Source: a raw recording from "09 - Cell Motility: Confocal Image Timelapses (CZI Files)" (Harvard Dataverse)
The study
Live cells with a constitutive red reporter were imaged in hydrogels (3D culture inferred) under three conditions, Control, Stiff and CondMed (inferred: untreated, gel stiffening, conditioned medium), with three gels per condition and three fields per gel, in four sessions. Species, cell type and gel composition are not stated.

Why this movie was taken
It is one of many recordings collected to track cell motility, not chosen for what it shows. This is CondMed, gel 3, field 1, hours 2-12; what hour 0 marks, and treatment timing and dose, are unknown. Left (grey): red reporter, maximum projection of 27 planes (nominal step 5.67 µm). Right: the same signal in red over brightfield, middle plane only, used by the authors to track gel drift. 11 frames, 1 h apart; field 639 µm, 1.07 µm/pixel. Bright parts saturate. Drift is uncorrected, so motion shared by the whole field is gel or stage drift; cells may brighten or fade by changing depth, and lack of red does not mean lack of reporter. Any large round outlines in brightfield are unidentified.

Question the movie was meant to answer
Do the cells change position or shape over these hours in the CondMed condition, beyond any shared drift, and by how much?

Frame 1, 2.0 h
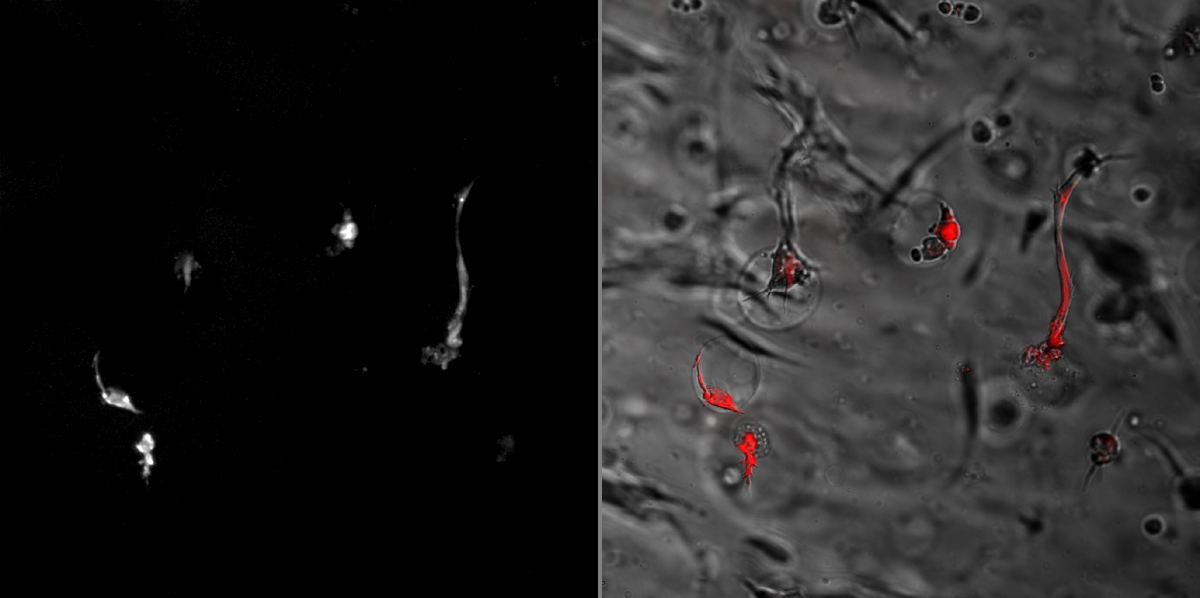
The cells here are single, reporter-carrying cells held in a hydrogel. In other 3D gels, a cell moves by extending actin-driven protrusions, gripping the matrix and contracting to pull its body forward, and it may need pores or must cut the network to make room. Conditioned medium carries factors secreted by other cells, which could promote or restrain this. The recording tests whether the cells reshape or relocate over ten hours.

At 2 h the population is already mixed, so some cells had spread before filming began. The longest cell stretches nearly 200 µm as a thin, slightly bent process with small side spikes, which suggests adhesion and tension along its length. Its lower end breaks into a granular, lobed mass against a round outline; this could be blebbing, a ruffling protrusion or fragmentation, and one frame cannot separate them. A second cell has a compact body with a slender tail curving along another round outline, as if guided by that boundary. Others are compact and lobed, probably poorly spread or stressed. Brightfield also reveals many spindle-shaped and branched forms with little or no reporter signal, so the bright cells represent only part of what may be living here. Movement cannot be judged yet.

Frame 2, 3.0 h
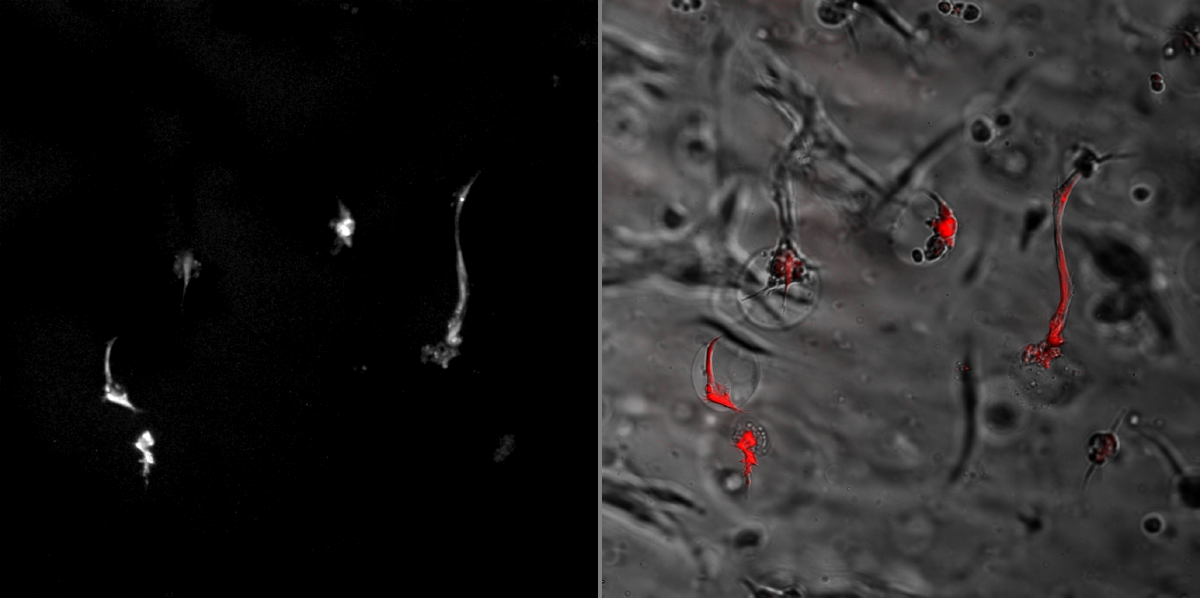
The labelled cells reshape more than they travel this hour; most bodies stay within a few micrometres of their earlier positions. The tailed cell changes most: its tail thickens and its tip swings about 25 µm, while the opposite, pointed end holds in place. The body narrows into a bright wedge. This fits actomyosin tension pulling the cell taut between a stable adhesion and a shifting one, with cytoplasm probably moving into the tail. The shaft has peeled off the wall it followed at 2 h, but the tip now meets the round outline's upper edge, so that boundary may be a place to grip more than a track to follow.

The bright central cell lengthens its own arm by about 15 µm along another round outline, probably by actin-driven protrusion. In the faint cell of the upper outline, reporter fills a fine downward process that brightfield already showed at full length at 2 h. Below the labelled cells, an unlabelled, elongated cell rounds up and shifts by about 25 µm, so some neighbours are truly moving. The longest cell keeps its bend and granular end, with no sign of progressive fragmentation. The compact cell only rearranges its lobes slightly.

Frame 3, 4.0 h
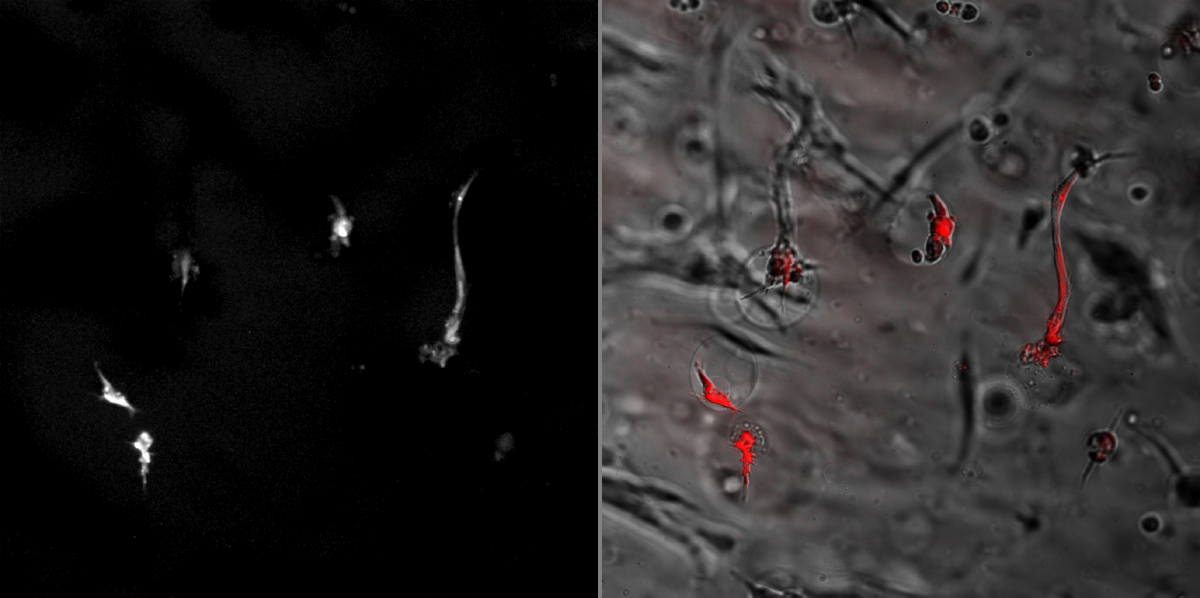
The tailed cell is pulling in its tail while keeping its opposite end anchored. Its tail tip leaves the upper edge of the round outline and ends about 35 µm away, close to the outline's left side, so it exchanges one contact zone for another. The cell shortens from roughly 80 to 65 µm, while its lower point moves only a few micrometres beyond the small shared drift. Tail and body merge into a thicker spindle, with fine spikes on one flank. This fits release of a tip adhesion followed by actomyosin contraction, with the spikes probably making new contacts. It is not yet net migration, because the body has barely advanced.

The unlabelled cell below moves about 24 µm again in the same general direction and now tapers ahead of its body, toward a bundle of unlabelled spindle cells. Two successive shifts with a changing shape suggest active crawling, although its depth is unknown.

The compact cell becomes narrower and spikier, suggesting active protrusion, but gains only a few micrometres. The faint cell's fine downward process holds its length, and the longest cell remains stable, including its granular end.

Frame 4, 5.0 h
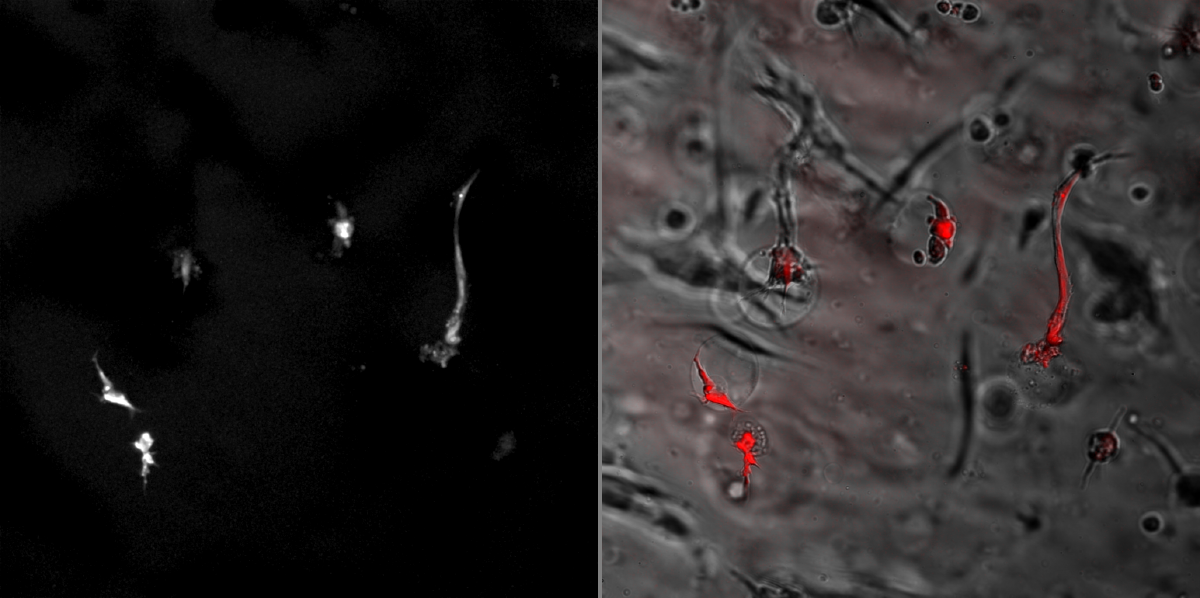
The tailed cell reverses last hour's retraction and sends its tail out again. The tail tip advances roughly 10-15 µm along the left edge of the round outline, while the opposite point holds to within a few micrometres, so the cell returns to about 80 µm long. Its tail thins and kinks away from a compact wedge of body near the lower end. This fits renewed actin-driven protrusion, although pulling between two held ends could also thin the tail. The flank spikes stay in place, consistent with adhesions. Shared drift is negligible, so these are real shape changes, but the body moves only a few micrometres. The 4 h shortening now looks like one phase of a protrude-and-retract cycle.

The unlabelled cell below behaves quite differently: it has left its 4 h position, and a similar dark body now sits about 55 µm farther on, against the unlabelled bundle. If this is the same cell, as its path suggests, it has covered about 100 µm since 2 h and shows that cells here can travel.

The compact cell pushes out a side spike of about 10 µm, probably probing sideways. The faint cell's fine process and the longest cell hold steady.

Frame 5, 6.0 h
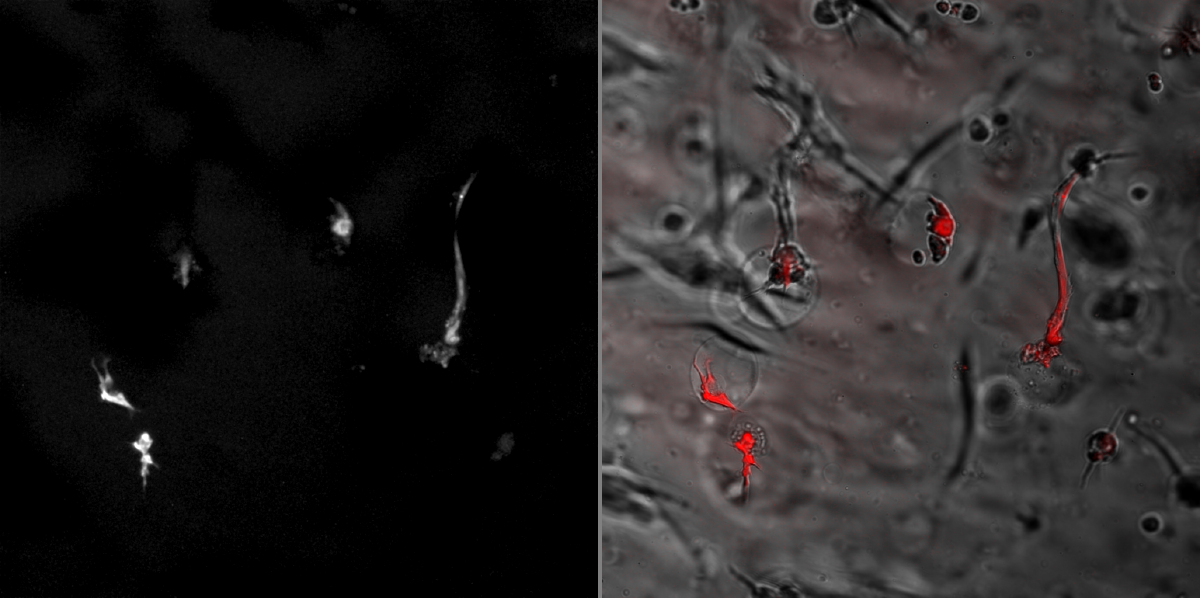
An unlabelled or weakly labelled cell outside the imaged plane pulls in sharply. Beside the longest cell, a blurred spread cell loses a trailing arm roughly 60-80 µm long and draws into a compact oval whose centre shifts nearly 30 µm away from the lost arm. The smaller dark mass that the arm ran past was already there and stays put, so one cell retracting fits better than a single body dividing or two cells rounding up. Neighbours stay equally sharp and in place, so a shared focus shift is unlikely. Release of the rear followed by contraction would explain it; in other 3D matrices, RhoA-driven actomyosin contraction retracts the rear (PMC6863396). Some movement in depth remains possible.

The tailed cell now splits its single tail into two fine prongs, each about 20-30 µm long, while its lower point stays put and its overall length falls only slightly. Competing actin-driven protrusions probably explain this, with the cell sampling two paths without committing its body to either.

The faint cell in the upper outline rearranges its lobes and shortens its downward process by roughly 10 µm; its sideways process persists from earlier. The longest cell and its granular end keep their shape, but its upper part dims where the contracted mass now lies, probably by shadowing.

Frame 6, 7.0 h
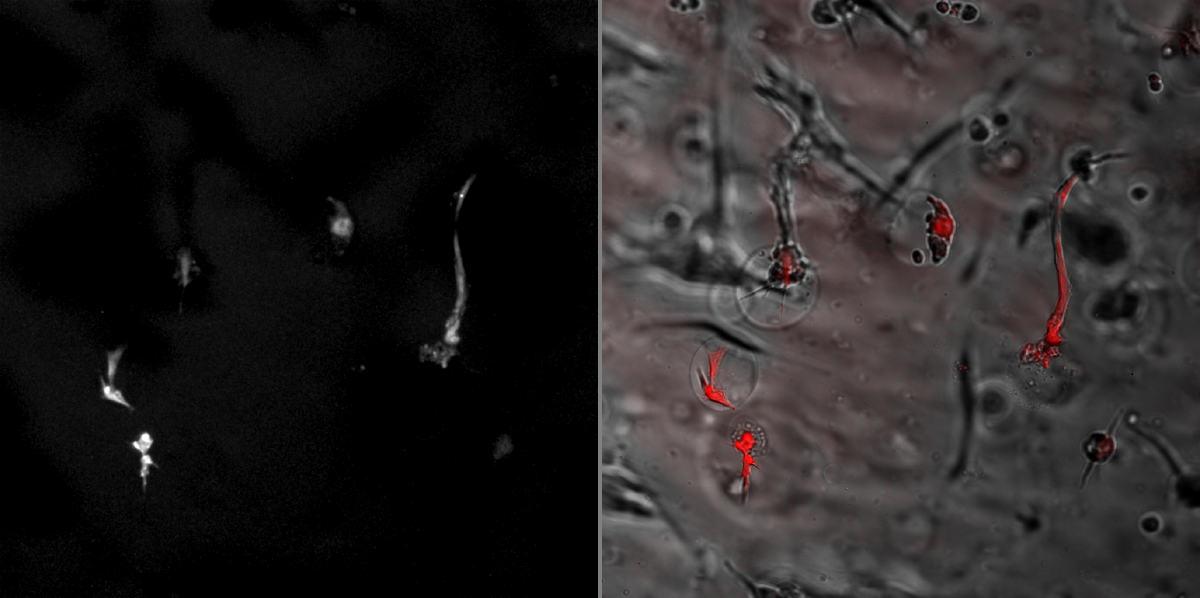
The tailed cell now favours the inner of its two prongs, which advances about 20-25 µm and broadens into a fan-shaped sheet near the top of the round outline. The outer prong shortens by roughly 10 µm and loses reporter from its tip; brightfield still shows it, so it is drained and thinned more than withdrawn. This is consistent with actin assembly and new adhesion being concentrated at one front while the other loses ground. The lower point withdraws only about 5 µm with negligible shared drift, so the cell has reoriented without yet moving its body far.

The faint cell in the upper outline lengthens its fine downward process again, by about 10 µm, and reporter fills its tip, while its sideways spike persists. Its shortening at 6 h therefore looks like part of reversible probing. Beside it, a blurred unlabelled cell no longer shows the diagonal arm that crossed the outline; it probably retracted, though movement in depth is possible. The cell that pulled in beside the longest cell stays compact, so that contraction was not a brief flicker. The longest cell remains stable.

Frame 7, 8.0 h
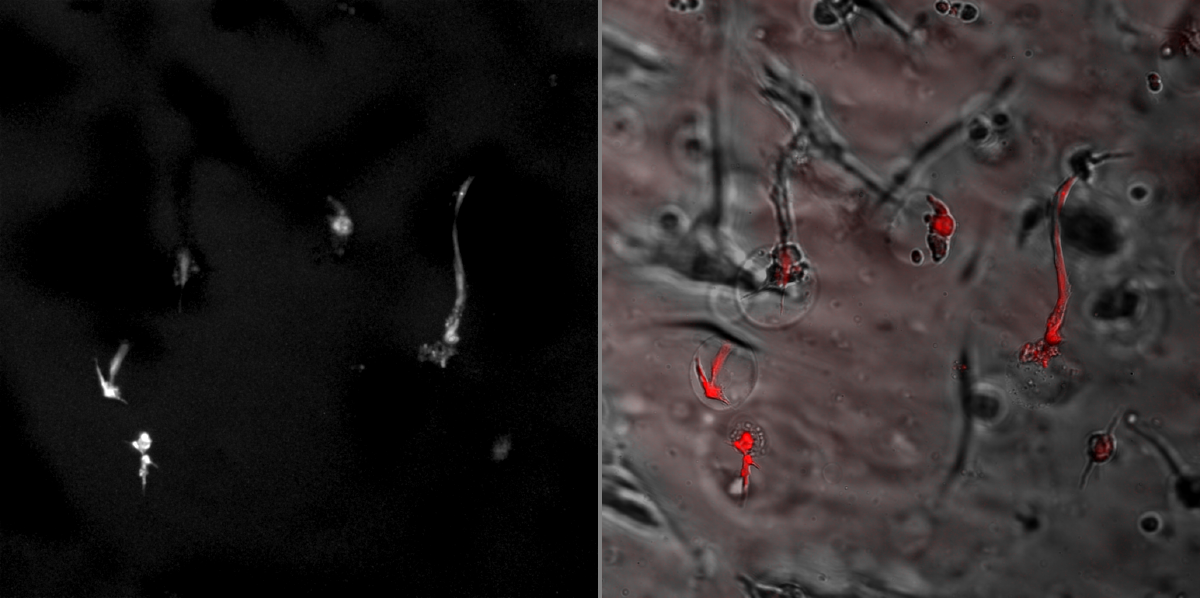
The tailed cell loosens its rear while still probing in two directions. The pointed lower end, which had reached the rim of the round outline since 2 h, pulls in by about 10 µm; the body behind it draws up by a similar amount, leaving fine strands. Neighbours hold position, so this is not shared drift. Release of the rear adhesion and contraction would explain it, as in rear retraction elsewhere (PMC6863396). The outer prong regrows by about 10 µm and refills with reporter along its length. The inner prong keeps its reach near the top of the outline but narrows from a fan to a rod, giving the cell a V shape. In other 3D settings, protrusions of one cell compete until the losers retract (PMC7265309); here neither has yet lost.

The faint cell in the upper outline keeps both its downward process and its sideways spike and looks more lobed, consistent with continued probing or blebbing.

The cell that contracted at 6 h shifts about 15 µm toward the longest cell, while the smaller mass beside it stays still, so this looks like movement of one cell. A round body near the unlabelled spindle shifts about 10 µm. Depth changes could contribute to both. The longest cell, its granular end and the compact cell remain stable.

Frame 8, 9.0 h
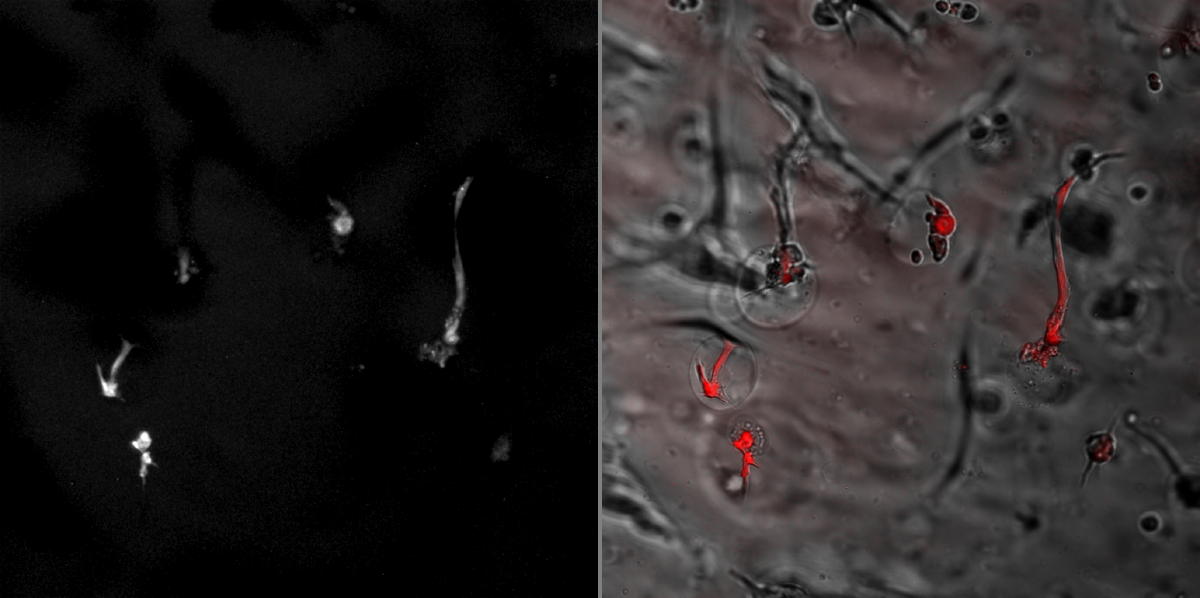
The tailed cell again favours its inner prong, which now flares into a short T-shaped tip at the upper edge of the round outline. The gain in reach is only about 5 µm, so the cell is probably spreading and adhering where it meets that edge more than advancing. The inner prong is thinner, as expected if it is drawn taut between the new contact and the body. The outer prong shrinks by about 5 µm, and fine strands remain at the lower point, resembling retraction fibres left as the rear loosens. The body barely moves, and given last hour's reversal, this bias could also be temporary.

The faint cell in the upper outline withdraws its fine downward process, about 25 µm long, which is now lost in brightfield as well as in the reporter. Its sideways spike persists, so the loss is local and not a general collapse. The compact cell below drops a side spike of about 8 µm but stays in place. The longest cell and its granular end remain stable.

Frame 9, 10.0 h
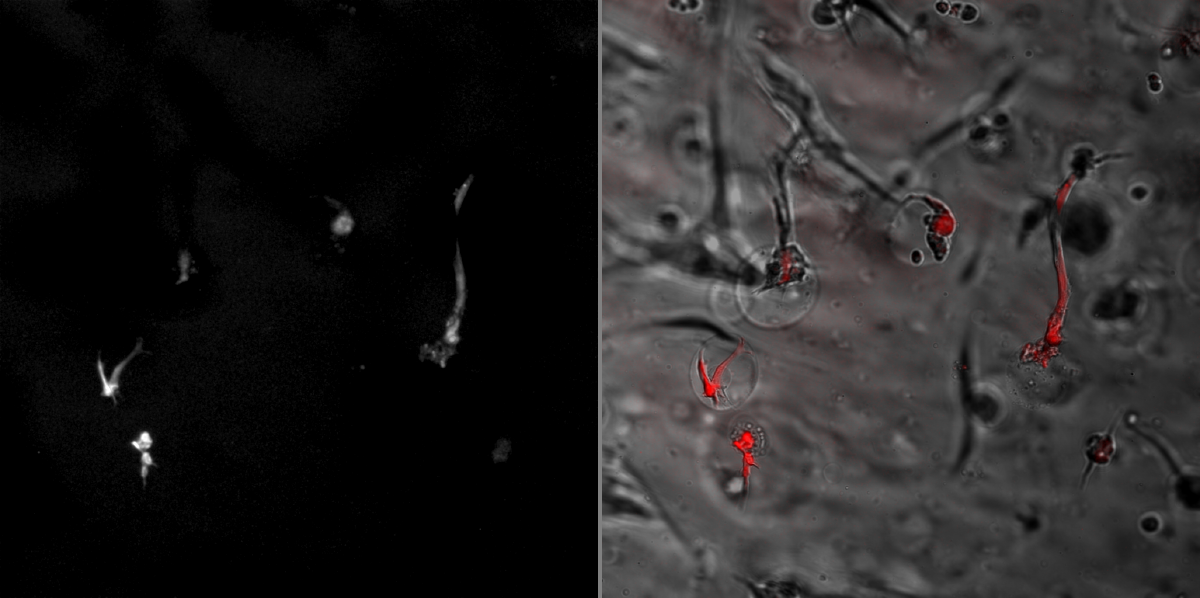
The central cell sends out a new exploratory process this hour. Brightfield shows a thin arc reaching about 25 µm beyond its old arm tip along the round outline, toward the end of an unlabelled strand, while almost no reporter has entered it. A thin, actin-driven extension with little cytoplasm would look like this. The cell's body holds its place.

The tailed cell is still testing two fronts, now with both extended at once. Its outer prong regrows by roughly 10-12 µm and becomes brighter along its length. The inner prong's forked tip swings about 15 µm sideways, away from the outer prong, and its shaft becomes thinner and dimmer. Cytoplasm may be shifting into the outer prong while the inner one is drawn out by its moving tip. The body moves no more than a few micrometres, so probing still outpaces migration. A labelled spike about 10 µm long now points downward from the body, while thin strands remain at the old rear, so retraction fibres and a new probe may be present together.

The faint cell in the upper outline reshapes its lower lobe into a small angled foot and shows a short, thin downward process again in brightfield. The longest cell stays in place; its upper segment is dim where the blurred mass overlaps it, most simply by shadowing. The compact cell is stable.

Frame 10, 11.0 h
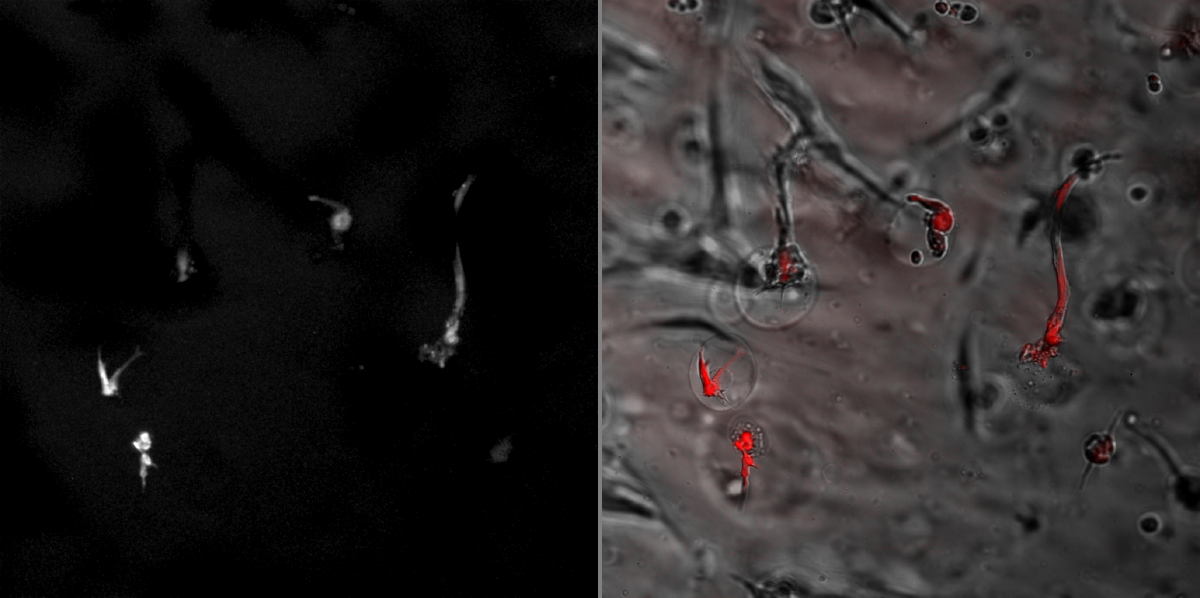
The central cell is turning its fine exploratory process into a thick, blunt-ended arm. At 10 h brightfield already showed the thin arc reaching slightly farther along the round outline, so the 20-25 µm gain in labelled length is reporter-carrying cytoplasm filling a process already there. Its body shifts about 4-5 µm toward the arm and the opposite lobe draws in slightly, while nearby structures hold within 1-2 µm. Contraction against a newly gripping front could drive this, but it is too small to call migration.

The tailed cell's inner prong pulls back about 8 µm, so its tip leaves the upper edge of the outline. It keeps a smaller, dimmer fork, and its shaft becomes a thin, straight strand, while the outer prong stays bright and thick. This supports cytoplasm shifting toward the outer front, though earlier biases reversed.

A blurred, unlabelled spindle left of the longest cell appears to withdraw about 45 µm of its lower arm, continuing a shortening visible over the previous hour, probably by retraction, though movement in depth is possible. The blurred cell beside the longest cell shifts a further 10-15 µm and now lies across its upper part. The longest cell itself remains stable.

